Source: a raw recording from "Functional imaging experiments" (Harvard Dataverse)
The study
The authors recorded one mushroom body output neuron type (MBON03, MBON04 or MBON22) per fly in 27 tethered Drosophila, each in five 5-minute trials. Labels suggest single-housed flies, group-housed flies, and single-housed flies never given a second fly; these meanings are inferred.

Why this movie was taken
It is one recording of many, not chosen for its content, and may be uneventful. The head-fixed adult female on an air-supported ball was single-housed and apparently never met a second fly. This is epoch 5 of 5, alone, 2 h after epoch 3; epoch 1 is its control. Neurites of MBON04 (MBON-beta'2mp-bilateral) are imaged in one two-photon plane. Top, green: GCaMP6s (calcium). Middle: GCaMP6s dF/F, black (0 or less) to pale yellow (2.5 or more), F0 being each pixel's 20th percentile. Bottom, magenta: tdTomato, a calcium-insensitive structural marker. 300 frames, 1.00 s apart, each the mean of 8 raw frames; 0.311 µm/pixel; orientation unknown. No timed stimulus; walking not shown. Rigidly aligned and smoothed; exposed edges filled by reflection. Focal drift, deformation and bleaching are uncorrected, so changes shared with tdTomato may not be calcium. The authors excluded the first minute because laser onset appeared to affect fluorescence.

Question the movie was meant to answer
Does calcium in MBON04 neurites change during this trial, where and when, and is any change independent of tdTomato?

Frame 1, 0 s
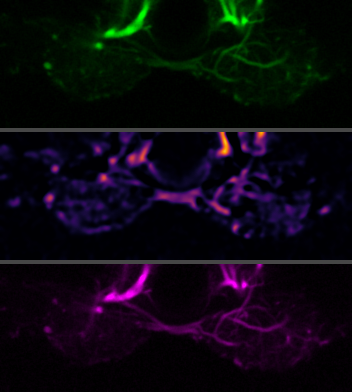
MBON04 is a mushroom body output neuron of the fly brain, and the plane cuts through its neurites on both sides of the midline. Thick, strongly labelled processes enter on each side, a commissural bundle crosses between hemispheres, and finer branches spread into arbors, with the larger ones clearest on one side; this plane alone cannot sort dendrite from axon. From other work, cholinergic Kenyon cells excite such neurons in the β'2 zone, dopamine neurons adjust those synapses with experience, and MBON04, thought to be glutamatergic, passes the result to neuropil on both sides. Spikes and synaptic input raise calcium, which GCaMP6s reports with a decay of a second or more, so brief events blur together here. With no companion and no timed stimulus, this trial probes spontaneous or self-generated activity.

At the start, GCaMP6s is already above its low reference level in the commissure, several branches and especially the thick neurites, while the fine arbors are only weakly raised. This could be real calcium, but laser onset, later bleaching or focal drift would give the same starting excess. tdTomato marks the same branches, confirming the anatomy, but one frame cannot show whether it changes too, so the neuron's activity remains undecided.

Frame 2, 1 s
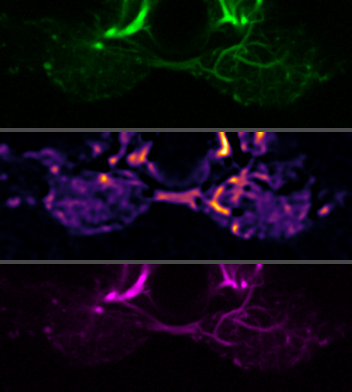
MBON04 gains GCaMP6s signal across much of its visible tree within this second, rather than at a single branch. Relative to tdTomato, the fine arbors of the two hemispheres rise by about a fifth and a third and the commissure by about a sixth. The curved branches beside the commissure also climb without matching tdTomato gain. The thick neurites hardly change relative to tdTomato, so their high dF/F mainly reports structure lying in the plane. A bouton-like spot at one arbor's outer edge dims in both markers and should not be read as calcium.

A bilateral rise would fit shared drive to the left and right MBON04s, or spikes spreading through their crossing processes, but one-second averages cannot separate these. The laser has just come on, and this fly's four other trials all open with the same one-second jump in both arbors. A response triggered by laser onset, whether neuronal or in GCaMP6s itself, is therefore much likelier than spontaneous activity.

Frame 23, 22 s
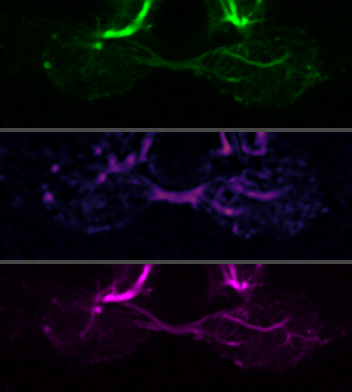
MBON04 loses its early GCaMP6s signal across both hemispheres here. Relative to tdTomato, both fine arbors peak at 3 to 4 s, about 40% above where they stand at 22 s, and fall steadily in between. The commissure rises later, peaks at 5 to 8 s and is still slightly raised at 22 s. The commissure's delay could mean that calcium enters mainly in the fine branches and builds and clears more slowly in the crossing fibres, though that is a guess.

The decline outlasts GCaMP6s decay after one brief event. However, this fly's four other trials show the same early peak followed by decline, so it is tied to the start of imaging and probably reports a fading response to laser onset. Faster bleaching of GCaMP6s is unlikely, because the thick neurites keep a steady ratio of the two markers throughout.

The brain also shifts in depth. The curved branch beside the commissure fades, stands out again between 11 and 16 s and is largely lost by 22 s, while a different branch emerges in the opposite arbor in tdTomato.

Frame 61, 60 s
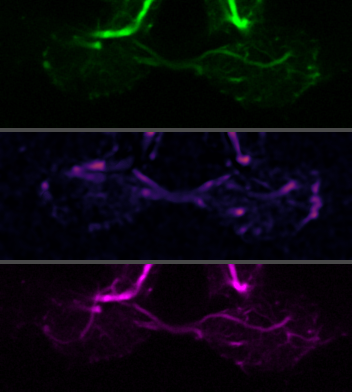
MBON04 probably undergoes a calcium rise on one side here, in the more extensive arbor, while the brain moves repeatedly in depth. At 41 s GCaMP6s relative to tdTomato jumps in that arbor by roughly a fifth, then declines over about 12 s to its starting level by 54 s, as tdTomato stays level. The opposite arbor shows no more than a one-second flicker and the commissure barely changes. A shared burst would raise both sides, so this is better explained by local input. Other work describes synapses from other mushroom body output neurons directly onto MBON04's axon terminals (PMC7909955), which could act on one side, but the source is not visible.

The brain leaves its resting depth at about 25, 31, 40, 49 and 56 s, each time for a few seconds. The curved branches and thick neurites beside the commissure enter the plane in both markers, so their high dF/F is structural. The commissure's falling signal is shared with tdTomato as its depth changes. A body movement could cause this, but behaviour is not shown.

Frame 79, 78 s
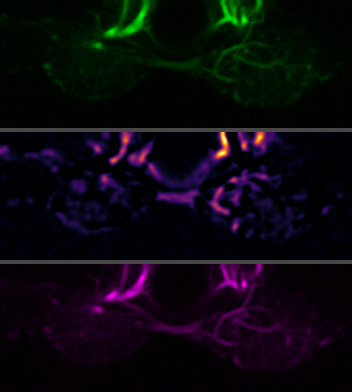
MBON04 probably undergoes a weak, bilateral calcium rise from about 69 to 75 s, but the most striking changes come from the brain moving back and forth in depth. The hooked branch beside the commissure and extra thick neurites appear at 63 s, are gone at 66 s, return by 69 s and stand out again at 78 s in both markers, so their high dF/F is not evidence of firing. The commissure's dF/F also largely follows these switches. Struggling, walking or feeding-type movements could shift the brain this way, but behaviour is not shown.

Comparing similar depths helps: the fine arbors of both hemispheres carry more diffuse GCaMP6s at 72 s than at 63 s, and at 75 s than at 66 s, without matching tdTomato gain. The lift is weaker by 78 s than at 69 s. Shared input or spontaneous firing would fit, and laser onset is now an unlikely cause, though imperfectly matched depth could contribute.

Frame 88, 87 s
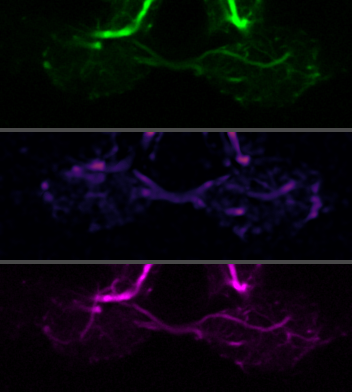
MBON04 shows no clear new calcium event here; most of the change comes from the brain moving in depth and then settling. The hooked branch beside the commissure and the extra thick neurites fade from both GCaMP6s and tdTomato, with a small return at 81 s, and are largely gone by 84 s. The commissure's dF/F falls mainly between 82 and 84 s, just as its outline changes in tdTomato, so the fall cannot be read as the neuron quieting.

From 84 to 87 s the plane is nearly steady, and the fine arbors of both hemispheres carry weak, diffuse GCaMP6s with little further change. Low activity could sustain this. A descending branch in the less extensive arbor is clear in tdTomato but weak in GCaMP6s: it stands out from its surroundings, at roughly half the GCaMP6s-to-tdTomato ratio of the commissure. It therefore contains sensor, and low resting calcium or relatively little sensor would both fit.

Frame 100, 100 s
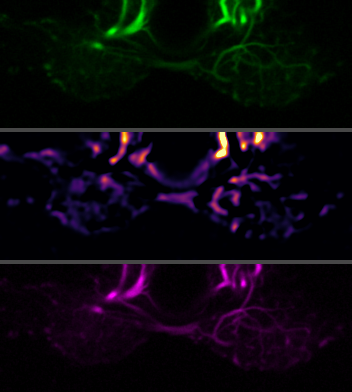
MBON04 stays near its low level until about 98 s, then gains a little calcium as the brain shifts abruptly in depth. The brain makes a partial excursion at about 90 to 92 s, when the commissure brightens in tdTomato as well as GCaMP6s and split thick neurites appear, then returns by 95 s. Relative to tdTomato the commissure hardly changes, so its rise and fall in dF/F is structural. The less extensive arbor is flat, while the more extensive one is slightly lower at 89 to 95 s.

At 100 s the hooked branch and extra thick neurites return in both markers, and the descending branch in the less extensive arbor disappears from tdTomato. The very high dF/F there mainly reports neurites entering pixels that were previously dim. Underneath it, GCaMP6s relative to tdTomato is about 10% higher than at 98 s in both fine arbors and slightly higher in the commissure. A weak bilateral rise accompanying the displacement is therefore plausible. A body movement could have displaced the brain, though behaviour is not shown.

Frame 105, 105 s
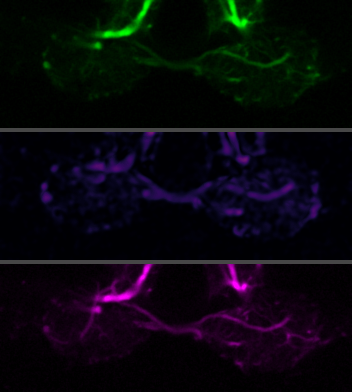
MBON04 probably lets a weak, bilateral calcium rise fade as the brain returns toward its earlier depth. From 100 to 102 s the neurites hold their displaced arrangement, and GCaMP6s relative to tdTomato stays slightly raised in both fine arbors and the commissure. Between 102 and 103 s most of the high dF/F in the hooked branch and thick neurites vanishes as tdTomato shows those neurites leaving the plane, so that collapse is not the neuron falling silent.

Across the return, GCaMP6s relative to tdTomato falls by about 10% in the less extensive arbor and the commissure between 102 and 105 s, and less in the other arbor. That fits calcium clearing after a brief rise, at a pace GCaMP6s allows. The change is only a few times the frame-to-frame noise, so the event is small. The descending branch in the less extensive arbor returns in tdTomato, again with weak GCaMP6s, so its low signal is not confined to one moment.

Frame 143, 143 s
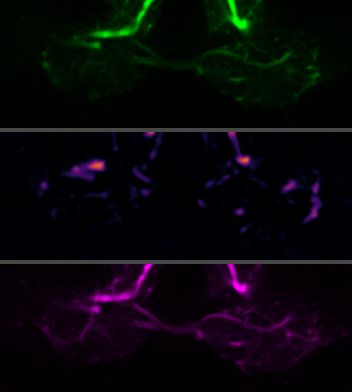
MBON04 drifts down to a low calcium level here after one small, brief rise. At 109 s GCaMP6s relative to tdTomato lifts by up to 10% in both fine arbors for one to two seconds, then falls below its earlier level by 112 s. From there both arbors and the commissure decline together, slowly, by a further few per cent. Because the ratio falls on both sides of the midline and across several depths, falling drive is a better explanation than focus.

The brain keeps moving through depth meanwhile, with excursions at about 110, 116, 123, 131 and 139 s, spaced six to eight seconds apart. At 123 to 131 s the hooked branch, extra thick neurites and a faint arching process between the hemispheres come into the plane, and their high dF/F follows the structure in tdTomato. At 137 and 143 s the brain rests at the opposite extreme, where the commissure's dF/F is blank largely because less of it lies in focus. The descending branch shows a longer course in tdTomato there, with GCaMP6s still weak.

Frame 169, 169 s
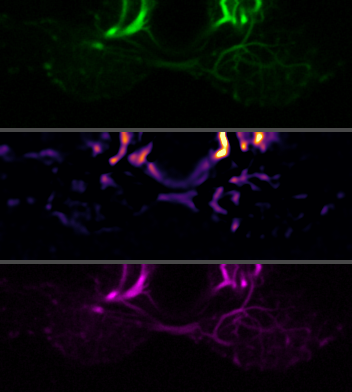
MBON04 shows no convincing calcium event here and appears to stay near its low level while the brain moves repeatedly between depths. Three returns to nearly the same plane, at 143, 156 and 165 s, give a useful test: tdTomato outlines the same neurites each time, and GCaMP6s dF/F in the thick neurites, outer-margin spots and fine arbors is almost unchanged. No lasting rise or decline therefore builds up across these 22 s, though brief firing between the matched moments could be missed.

At 147, 152 and 160 s the commissure regains dF/F as branches beside it enter focus in tdTomato, then loses it on each return. This makes depth the likely main cause of its loss in the previous interval too. By 169 s a larger shift brings in the hooked branch, extra thick neurites and arching process, with high dF/F, and removes the descending branch. Body movement is a plausible cause; any accompanying firing cannot be separated from the displacement.

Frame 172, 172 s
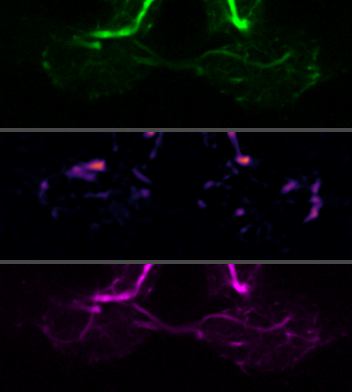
MBON04 shows no clear calcium event here; it stays near its low level while the brain moves back through depth over about three seconds. In both markers the arching process and hooked branch fade, the split thick neurites give way to a simpler pair, and a long branch through the more extensive arbor comes into view. By 172 s the neurites resemble the arrangement last held at 165 s.

The order is informative. GCaMP6s dF/F is high at 169 s, low almost everywhere at 171 s, then raised at 172 s in different places: the thick neurites' ends and the outer-margin spots. Signal at both extremes of the travel with little between them fits neurites entering normally dim pixels, rather than two bursts. Relative to tdTomato the fine arbors change little across these frames. The commissure is less certain: its ratio dips slightly at 171 s and partly recovers at 172 s, so any calcium fall is small and brief. The descending branch returns in tdTomato from 170 s, again with weak GCaMP6s.

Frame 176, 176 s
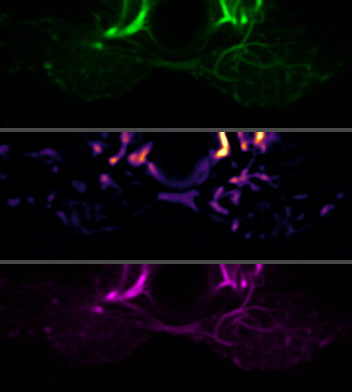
MBON04 probably begins to gain calcium at 176 s, as the brain makes an abrupt jump in depth. From 172 to 174 s the neurites keep the same arrangement in tdTomato, and GCaMP6s in the thick neurites, outer-margin spots and fine arbors barely varies, so little activity builds before the jump. At 175 s the old neurites remain at weaker dF/F with faint traces of the next arrangement alongside. This one-second average probably straddles the start of the shift, so the dimming need not be falling calcium.

By 176 s the hooked branch, split thick neurites and arching process are in view, and the descending branch is gone, so the high dF/F there follows structure. In the more extensive arbor, however, GCaMP6s relative to tdTomato has risen about 10% in one second, and the commissure gains a little too, while the less extensive arbor is barely higher. A weak firing or input event may thus accompany the displacement. Such an abrupt jump fits a body movement better than slow drift, though behaviour is not shown.

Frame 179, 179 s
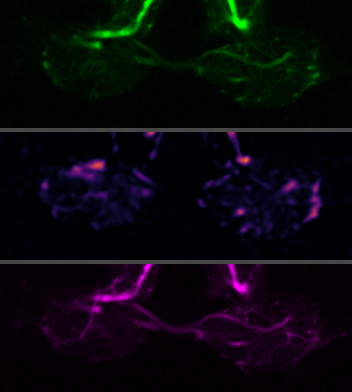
MBON04 carries a calcium rise in both hemispheres here, as the brain relaxes back through depth over about three seconds. By 179 s the neurites again lie as they did at 172 s, yet GCaMP6s relative to tdTomato is about 14% higher in the less extensive arbor and 20% higher in the more extensive one. A diffuse glow fills both arbors with no matching gain in tdTomato. Shared drive, or firing that spreads through the crossing processes, would explain a rise on both sides.

The hooked branch and arching process fade from 177 s, the long branch through the more extensive arbor emerges in tdTomato, and the split thick neurites become a simpler pair. The dF/F at the thick neurites' ends and outer-margin spots follows that rearrangement. The commissure's dF/F weakens from 178 s and is near zero at 179 s, but relative to tdTomato it stays almost level, so depth is the main cause. The descending branch lengthens in tdTomato and is slightly stronger in GCaMP6s than at 172 s.

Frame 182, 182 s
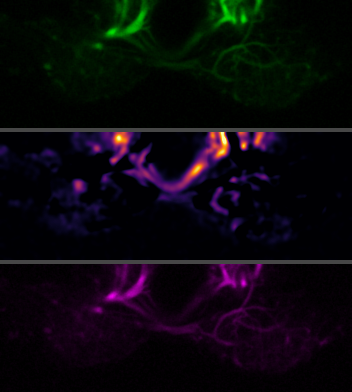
MBON04's calcium rise peaks in the more extensive arbor at 180 s and then begins to fade as the brain jumps in depth again. From 179 to 180 s the neurites hold still in tdTomato, while GCaMP6s relative to tdTomato climbs a further 7% in that arbor and stays raised in the other. By 182 s both arbors have fallen to only slightly above their level before 176 s. The commissure instead creeps upward to 182 s, later than the arbors, although the changing depth makes its timing less certain.

At 181 s one thick neurite begins to split in tdTomato, and by 182 s the hooked branch, split thick neurites and arching process are in view and the descending branch is gone. The arching process has high dF/F despite faint tdTomato, but its entry into normally dim pixels can explain that.

Shifts of this kind have recurred at intervals of about five to twelve seconds since the first half minute, most often about seven. A repeated body movement, perhaps of the proboscis or abdomen, would fit, but none is shown.

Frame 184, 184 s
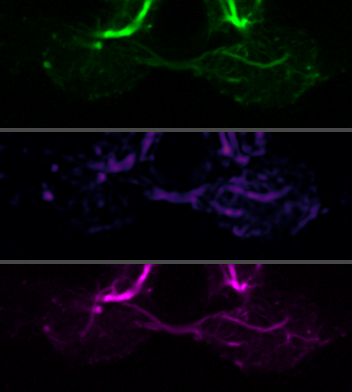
MBON04 still carries a weak calcium lift as the brain returns in depth, mainly in the more extensive arbor. By 183 s the arching process, hooked branch and split thick neurites have left the plane, so the loss of their high dF/F reports displacement. This return takes about one second, faster than the previous two, so a slow return is not a fixed feature of the repeated movement.

This return leaves modest GCaMP6s signal in the commissure, the long branch and the fine branches of the more extensive arbor. Relative to tdTomato, that arbor rises again to about 8% above 182 s and holds there at 184 s, while the less extensive arbor and the commissure change by only a few per cent. The lift is therefore probably a continuation of the rise that began at 176 s, now uneven between the hemispheres. The descending branch returns in tdTomato, with weak but detectable GCaMP6s.

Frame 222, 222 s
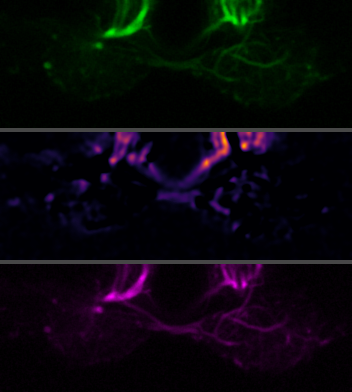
MBON04 lets its earlier rise fade by about 188 s, then undergoes two further weak calcium rises before going quiet. From 192 to 196 s both fine arbors brighten by about 15 to 20% relative to tdTomato compared with 189 to 190 s. The lift spans several depths, including a displacement at 196 s, so focus does not explain it. From 200 to 202 s a second rise is strongest in the more extensive arbor, about 15% above 199 s, while the other arbor is only briefly and slightly higher. MBON04's two sides are therefore not always driven together. By 205 s both have subsided, and the more extensive arbor is at its lowest of the interval from 213 to 220 s.

The commissure loses its dF/F at 190 s, regains some at 197 s and is nearly blank at 203 s, but relative to tdTomato it is as high at 203 s as at 197 s, so the last loss is depth.

The brain shifts at about 187, 191, 196, 207 and 214 s. At 222 s a larger shift brings in the hooked branch, split thick neurites and arching process, whose high dF/F again follows structure.

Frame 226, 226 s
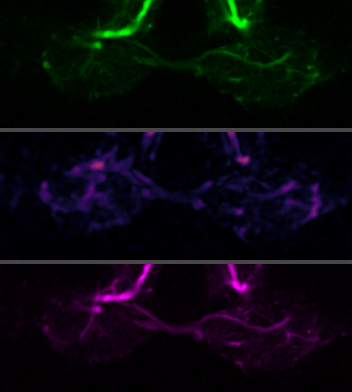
MBON04 gains calcium here, first in the less extensive arbor and then on both sides. GCaMP6s relative to tdTomato jumps by nearly a fifth in the less extensive arbor between 222 and 223 s and stays there. The more extensive arbor is almost unchanged at 223 s and climbs to about 15% above its 222 s level by 226 s. The commissure has barely risen. A lead of a few seconds on one side suggests local input or drive that reaches the two hemispheres unequally, rather than a single shared burst.

The brain moves meanwhile: the neurites partly return at 223 s, slip back toward the displaced arrangement for 224 and 225 s, then settle at 226 s with the simpler thick neurites. The commissure's dF/F strengthens and falls with these switches, so it does not report separate bursts.

The descending branch in the less extensive arbor now shows clearly in GCaMP6s. Its signal relative to tdTomato is about double its usual level, while its tdTomato is no stronger, so this sensor-containing neurite has probably gained calcium from a low resting level.

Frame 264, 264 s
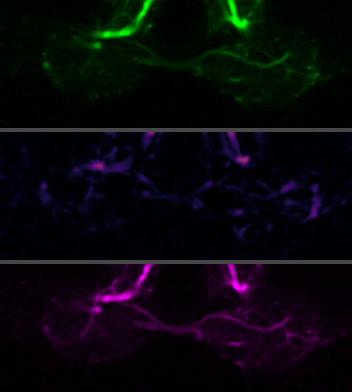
MBON04 reaches its largest calcium rise since the first half minute here, then lets it fade. Both fine arbors climb further to a peak at 227 to 229 s, about a third above 222 s in the less extensive arbor and a quarter above it in the other. The commissure peaks at 230 to 231 s, after the arbors. tdTomato shows no such rise, and the thick neurites keep a steady ratio, so neither focus nor bleaching accounts for it.

The signal drops by 237 s, then recovers partly from 239 to 245 s, again more on the less extensive side, and is back to its low level by about 250 s. Two humps over 25 s suggest renewed or prolonged drive rather than one brief event.

The descending branch responds most. Its GCaMP6s relative to tdTomato is at 228 to 230 s more than twice its usual level, and is still somewhat raised at 264 s. A long-lasting rise in one branch would fit local synaptic input or slower clearance there.

Depth shifts continue, and the bright thick-neurite ends at 239 s follow them.

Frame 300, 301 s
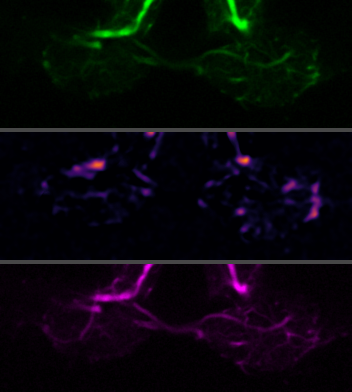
MBON04 carries one more weak calcium rise, shared by both hemispheres, from 270 to about 277 s, then returns to its low level as the trial ends. At 270 s the arching process and split thick neurites enter the plane in both markers, so their high dF/F follows structure. Relative to tdTomato, both fine arbors rise to a peak at 271 to 272 s, about 15 to 20% above 264 s, and are back down by 279 s. The commissure peaks at 276 to 277 s, later than the arbors. At 289 s, at nearly the depth of 276 s, both arbors are lower without matching tdTomato loss. Firing or synaptic drive would fit.

At 283 and 301 s the neurites return to nearly the same plane with similar weak arbor signal, and no lasting build-up appears. The commissure is blank at both moments but raised at 289 and 295 s, tracking depth.

Across the trial, then, MBON04 shows several weak to moderate calcium rises separable from tdTomato, mostly bilateral, occasionally one-sided, and largest at 227 to 231 s. Brain movement causes most of the brightest dF/F.

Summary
MBON04 collects mushroom body output; other work gives it sparse dendrites in β'2mp and dense axonal projections to both hemispheres (PMC4273437), so much of the bilateral arbor imaged is probably axonal. Here the fly was alone, without timed stimuli. GCaMP6s in both fine arbors jumped within a second, peaked at 3 to 4 s about 40% above its level at 22 s, then faded. All four other trials of this fly open the same way, so this belongs to laser onset. Later, GCaMP6s rose relative to tdTomato at 69–78 s, about 99–102 s, 176–184 s, 192–196 s, 222–249 s and 270–277 s in both hemispheres, and mainly in the more extensive arbor at 41–54 s and 200–202 s. The largest, at 227–231 s, reached a quarter to a third above its start. Between them MBON04 sank slowly from about 112 s to its lowest level at about 150–168 s. The brain meanwhile moved in depth about every seven seconds, from an unseen cause.

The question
Yes, weakly to moderately. The brightest dF/F, in thick neurites, hooked branch and arching process, follows structure in tdTomato; apart from a small slow drift, the thick neurites keep a steady ratio of the two markers. In the fine arbors depth explains almost none of the rapid variation in GCaMP6s relative to tdTomato, and the two sides vary together, so these changes are independent of tdTomato. The best cases are the rise from 172 to 179–180 s and the fall from 245 to 264 s, each in nearly one plane. The commissure's dF/F mostly reports depth, but relative to tdTomato it tends to follow the arbors a few seconds late. Faster bleaching of GCaMP6s does not fit. Fast firing remains unresolved at one-second averaging.

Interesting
First, some rises follow a brain displacement (41, 100, 176, 222 s), but many displacements bring none, and over 38 of them the mean change does not exceed chance. With one every seven seconds, coincidence is expected. MBON04 may still receive movement-related drive; simultaneous video of legs, proboscis and abdomen would test it.

Second, the two sides sometimes part: the more extensive arbor rises almost alone at 41 s, and the less extensive one leads at 223 s. Axo-axonal input onto MBON04 from other output neurons is known from the connectome (PMC7909955) and could act on one side. Confidence is moderate for the asymmetry, low for its cause. Silencing those inputs during bilateral imaging would test it.

Third, the descending branch in the less extensive arbor is weak in GCaMP6s for most of the trial, yet more than doubles at 228–230 s and fades over tens of seconds. It contains sensor, so local calcium entry from a low resting level fits. Whether it belongs to MBON04 is unproven; single-cell labelling would settle this, and would also identify the arching process (169 s).

